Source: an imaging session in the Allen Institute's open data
# One flash, three waves: the visual cortex of a resting mouse keeps answering after the picture has gone

A grating appears for a quarter of a second, and the screen goes blank. In the primary visual cortex (V1) of this mouse, only one neuron in six gives its sharpest response when the grating arrives. A third of the neurons wait about 200 ms. Another third rise nearly 300 ms after the grating has vanished.

These three waves obey different rules. The first reports the stripes, down to their position. The second swells when the grating changes, and also before the mouse licks by mistake. The third is a rebound, timed from the end of the flash, that nearly disappears during running. This mouse made the differences easy to see, because it seldom ran and gave up its task halfway through the hour while the flashes carried on.

## The circuit and the experiment

V1 receives signals from the eye by way of the thalamus. They arrive most densely in layer 4 and the lower part of layer 3, then spread through the interconnected excitatory and inhibitory cells of layers 2 and 3. Layer 1, at the surface, holds a sparse population of inhibitory neurons.

The mouse, a 103-day-old female, carried a fast calcium indicator (jGCaMP8s) concentrated in the cell bodies of excitatory and inhibitory neurons alike. The recording covers 2,741 neurons in a block 400 µm wide, at eight depths from 37 to 322 µm, each sampled 9.5 times a second. Activity is given as ΔF/F, the percentage change in a cell's fluorescence. The flashes fell at varying moments between samples, so averages resolve time more finely than single samples do.

The mouse was at an early stage of learning to detect changes. A static grating flashed for 250 ms every 750 ms, 4,800 times. On 276 occasions its orientation turned by a right angle, and a prompt lick earned water. There were four gratings: 0° and its twin at 180°, which share one orientation, and 90° and its twin at 270°, which share the other.

For the first 28 minutes the mouse caught 76 of 83 changes (92%). It also licked at 23% of the repeated flashes that followed a pause in licking. Then it faded, and after minute 39 it answered none of 114 changes. It had been given about 1 ml of water and now ignored most free drops, so it was probably sated. It ran for only 6% of the hour.

## 1. Different neurons lead each wave

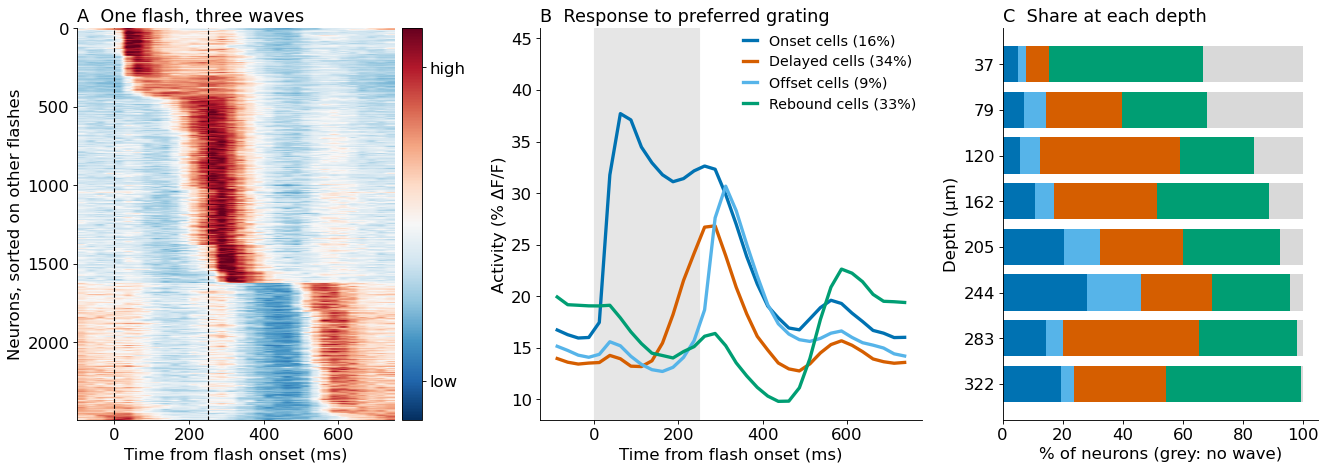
Neurons fell into groups by the moment of their steepest rise (panels A and B; the dashed lines and grey band mark the flash).

Onset cells, 16% of all neurons, were halfway to their peak about 30 ms after the flash began, on a clock that probably runs 10 to 20 ms early. Delayed cells, 34%, reached that point at 209 ms, while the grating was still on. Offset cells, 9%, followed at 273 ms, just after it ended, and form the tail of the second wave. Rebound cells, 33%, rose at 535 ms. The remaining 9% had no reliable rise. Typical rises were 11 to 17% ΔF/F.

Of the responsive cells, 82% fell into the same group in two separate halves of the flashes. Glow from surrounding tissue does not explain the groups: with all of it subtracted, their shares were 17%, 32%, 9% and 28%. The names mark a cell's dominant response, however, and many cells joined another wave more weakly. During stillness alone, 22% counted as delayed cells and 41% as rebound cells.

Selectivity loosened with each wave. In onset cells, the three non-preferred gratings drew on average 8% of the response to the preferred one. In delayed cells they drew 34%, and in rebound cells 67%.

The cells that follow the screen most promptly were concentrated in a band (panel C). Onset and offset cells together made up 12% of neurons at 120 µm, 46% at 244 µm and 20% at 283 µm. At 37 µm, in layer 1, 20 of the 26 responsive cells were rebound cells, though weak ones.

A plausible reading is that direct thalamic input drives a selective minority, and that slower recurrent or feedback input then recruits a broader population. The band might mark a zone of thalamic terminals, but the layers were not confirmed anatomically.

## 2. The third wave is a rebound from the end of the flash

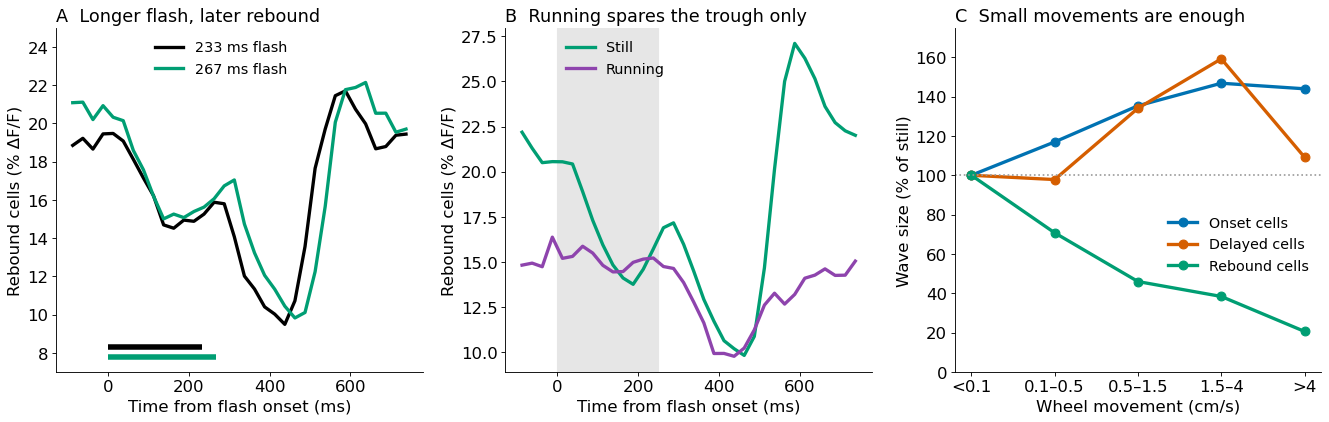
Rebound cells sank to a trough about 200 ms after the grating disappeared and then surged. The surge could be a late echo of the flash's beginning, a consequence of its end, or an anticipation of the next flash.

An accident of the display helps to decide. Some flashes lasted 233 ms and others 267 ms, about 200 of each. The extra 33 ms left onset cells unmoved (a shift of −1 ms) and delayed offset cells by 30 ms, as it should. It delayed the rebound by 40 ms (95% interval 31 to 47), and the trough moved with it (panel A). The third wave is therefore tied to the grating's disappearance, which it follows by about 285 ms.

Although each rebound cell was only loosely selective, together they carried a trace of the vanished picture. In the still mouse their rise identified which of the four gratings had just been shown on 78% of held-out flashes, where chance is 25%. After a change, the very first rebound matched the new grating 75% of the time and the old one 10%.

Other work offers two relatives. Visual stimuli can set off 3 to 5 Hz oscillations in mouse V1 (Einstein et al., 2017), especially when they are familiar (Gao et al., 2021), and such rhythms have been tied to the loop between thalamus and cortex (Nestvogel and McCormick, 2022). A delay of 285 ms would fit one cycle. Very brief grating flashes also evoke a late, orientation-selective reactivation (Funayama et al., 2015), although that study did not see it in field potentials with flashes longer than 200 ms.

My guess is that the end of the grating triggers inhibition, and that thalamic or cortical cells fire together when released from it. Calcium signals cannot show the inhibition itself.

## 3. Movement removes the rebound and leaves the trough

When the mouse was still, rebound cells rose by 15% ΔF/F. When it ran, they rose by 3%, about a fifth as much (95% interval 18 to 25% of the still value). The loss affected 94% of these cells, every depth and all eight longer running bouts. The trough reached about the same level in both states, so it was the surge that failed (panel B above). Mere fidgeting, with the wheel moving at about 1 cm/s, halved the wave (panel C).

Blur or dimming during movement should weaken all responses, and it did not. For the 90° and 270° gratings, shown in panel C, running made the first wave about 1.4 times larger and left the second about the same, while slower movement enlarged both. Over all four gratings the first wave grew only 1.1-fold, because of the swaps described below. Movement thus shifted activity from the blank interval to the flash.

The rebound was not a sign of lost interest. It was 28% larger during motionless pauses in the working half of the session than during stillness after the mouse had quit.

Movement is known to depolarise thalamic and cortical cells, partly through acetylcholine and noradrenaline, and that could prevent a rebound from inhibition. The fit with published oscillations is imperfect, though. Those have been reported at high as well as low arousal (Einstein et al., 2017), whereas this wave depended steeply on stillness.

## 4. Onset cells know where the stripes are, and sometimes trade places

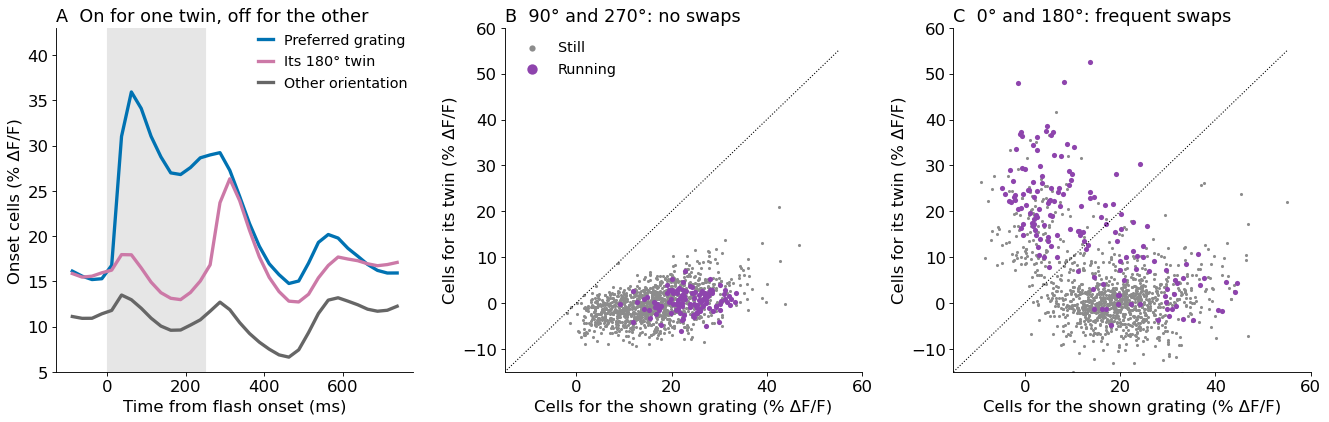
Onset cells treated twin gratings as opposites. A cell that rose by 22% ΔF/F to its preferred grating, on average, rose by only 2% when the twin appeared. When the twin disappeared, the same cell rose by about 10% (panel A). In 74% of onset cells, the largest response to a grating's disappearance came from the twin of the preferred one, against 25% expected by chance. Offset cells showed the mirror pattern in 71% of cases, so the two groups are probably one kind of neuron.

This is the classic behaviour of simple cells, whose receptive fields have separate light and dark zones. It implies that the twins have their light and dark stripes roughly exchanged. Removing one twin then changes the light at each point in the same direction as presenting the other.

The surprise is that this code was stable for only one orientation. With the 90° and 270° gratings, cells preferring the grating on the screen almost always outdid cells preferring its twin, with exceptions on 0.2% of still flashes and none during running (panel B; each dot is a flash). With 0° and 180°, the wrong set of cells won on 12% of still flashes and 63% of running flashes (panel C). Three-quarters of the still swaps came in one three-minute spell after a brief movement; otherwise the still rate was 3%. Swapped responses were full-sized, and 77% of swaps persisted into the next flash. Orientation itself stayed secure: the population signalled it correctly on 4,799 of 4,800 flashes.

The likely cause is the eye. Head-fixed mice shift their gaze mainly sideways, which moves vertical stripes, presumably the 0° and 180° pair, across the retina and leaves horizontal stripes unchanged. No eye positions were available, so this is an inference. If it is right, a change in which cells respond need not mean that any cell has changed its tuning.

## 5. A change spreads in the second wave, even when the mouse ignores it

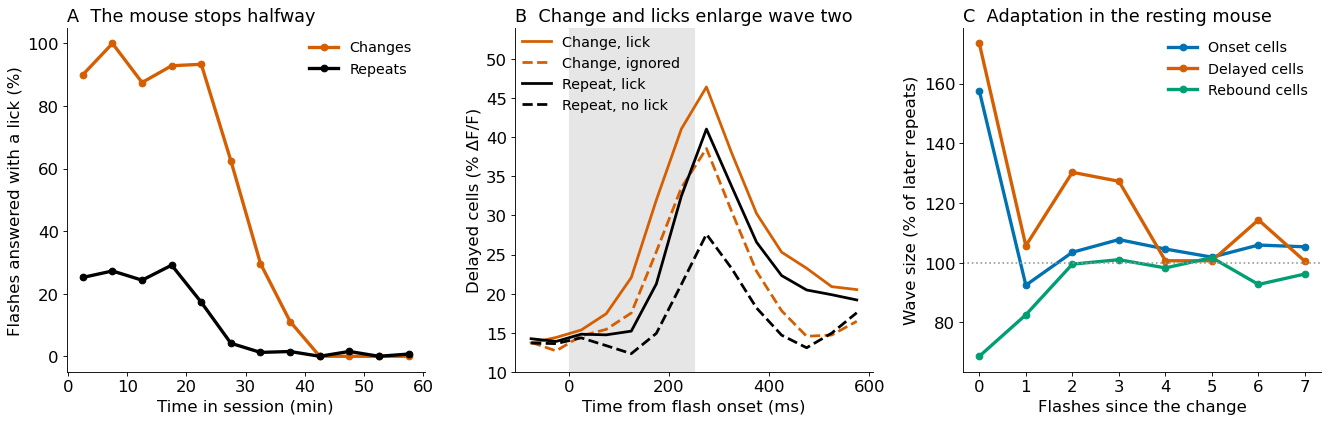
After the mouse had stopped working (panel A), 149 changes arrived while it sat still without licking. A new orientation enlarged the rise of onset cells 1.6-fold and that of delayed cells 1.7-fold. Part of the gain in onset cells came from starting lower, and their peak grew only about 1.2-fold.

The waves differed most in how many neurons took part. At 60 ms, 18% of neurons were more active after a change than after a repeat of the same grating. At 270 ms, 64% were, and only 3% were consistently less active. With all surrounding glow subtracted, the 64% became 49%. The excess activity of the whole population was four times larger at the later time.

Adaptation was abrupt. One repeat brought the first two waves down to about their settled size, although delayed cells recovered partly on the next two flashes (panel C). The rebound did the opposite. It was 31% smaller after a change and grew back over two repeats.

Little accumulated over the hour. The second wave to repeated flashes in the still mouse was 10% ΔF/F in the first ten minutes, 13% at its mid-session high and 9% in the last ten. The pattern that signalled orientation in the first ten minutes still did so without error in the last ten.

Changes that drew a lick raised delayed cells about a third further above their pre-flash level than ignored changes did (panel B), and onset cells a quarter further, though they also came earlier and with movement. Even so, V1 went on announcing changes that the animal no longer acted on. Adaptation of orientation-specific inputs, amplified by local recurrent connections, could explain this. The data do not require a learned prediction.

## 6. The second wave also swells before mistaken licks

While the mouse was working, delayed cells rose by 23% ΔF/F on the 135 repeated flashes that drew a mistaken lick from rest. They rose by 13% on the 376 that drew none. The response before a mistake began later than that to a correctly detected change and reached about four-fifths of its height (panel B above). The mouse licked after 9% of the flashes with the smallest fifth of second waves and after 50% of those with the largest fifth.

The surge came before the lick, which typically landed at 500 ms. On 51 mistakes the lick was late and the wheel stayed still for at least 350 ms. The second wave was still 1.7 times its usual size on these, while the first wave barely changed.

It is tempting to say that V1 imagined a change, but three results argue for caution. The population signalled the true orientation on all 135 mistakes. Wheel twitches without a lick also followed a larger wave, about 1.4 times the usual size on 36 flashes with no movement for 350 ms. And after minute 39, 157 flashes evoked waves large enough to rank in the top fifth, yet none drew a lick.

A late wave linked to the animal's report has been described in V1 from about 200 ms, mainly on correct detections and less on false alarms (Oude Lohuis et al., 2022). Here it also appeared for ignored changes, and before mistakes it lifted all four groups of cells. The most economical guess is that sensory change and a widespread signal related to arousal or impending movement both feed the same wave. Whether the surge helps cause the lick remains open.

## 7. Neighbours share little, and mostly in the second wave

Onset cells with different preferences were thoroughly mixed. Among pairs at clearly different depths, which cannot be one cell seen twice, 25% preferred the same grating when within 50 µm of each other sideways. Beyond 200 µm the figure was 26%. Close pairs of rebound cells also agreed at about the chance rate.

Delayed cells had a faint map. Close pairs agreed 30% of the time and distant pairs 25%, and the close figure exceeded all 300 shuffles of the cells' positions. The map mostly concerned stripe position; for orientation alone, agreement was 54% and 52%. Preference between 0° and 180° shifted along one axis of the patch, and between 90° and 270° along a roughly perpendicular one. Weak clustering of tuning is known in mouse V1 (Ringach et al., 2016), but V1's map of visual space is a simpler explanation here: neighbours probably look at the same light or dark stripe.

Flash-to-flash fluctuations were shared weakly but widely. In the still mouse, their correlation fell from 0.12 between adjacent neurons to 0.08 beyond 300 µm at the same depth. It was 0.07 between neurons stacked more than 150 µm apart. Subtracting all surrounding glow lowered these figures by about 40%. Much of the rest probably comes from waves that sweep the whole block.

## 8. A few cells stand apart

Over 100 neurons responded more to a change whichever of the four gratings it brought, even in the resting mouse. The strongest 20 or so, the tail of a continuum, gained over 15% ΔF/F for every grating. They may be broadly connected cells, perhaps inhibitory, that sum the second wave around them.

About 5% of neurons followed wheel movement, with correlations above 0.3 where chance values rarely passed 0.1. They made up 16% of cells at 322 µm but only 1 to 6% between 79 and 283 µm. The deepest cells may receive more of the input that signals movement.

When the flashes finally stopped, the typical neuron barely changed. But 47 rose by more than 50% ΔF/F, averaged over the remaining 19 seconds, and 30 of these were rebound cells. The flash train may have been holding them down all hour, although this happened only once.

Finally, one neuron at 79 µm jumped to almost three times its resting brightness and stayed high for more than a minute, until the recording ended. Its neighbours did not follow. Injury is as plausible as sustained firing.

## What this session can and cannot say

All of this comes from one patch of cortex in one mouse on one day, so it cannot show whether training created the later waves. The groups are defined by timing and may not correspond to cell types. Stillness means a still wheel and no licking; the pupil, eyes and face could have been active. Many cells that seemed to be silenced by movement lay at the edge of the image and were probably displaced, so I have not treated them as a population.

Within those limits, the session shows that a response averaged over a whole flash cycle would blend three separate things: what is on the retina, whether something has changed or the animal is about to act, and an echo that appears mainly when the body is at rest.

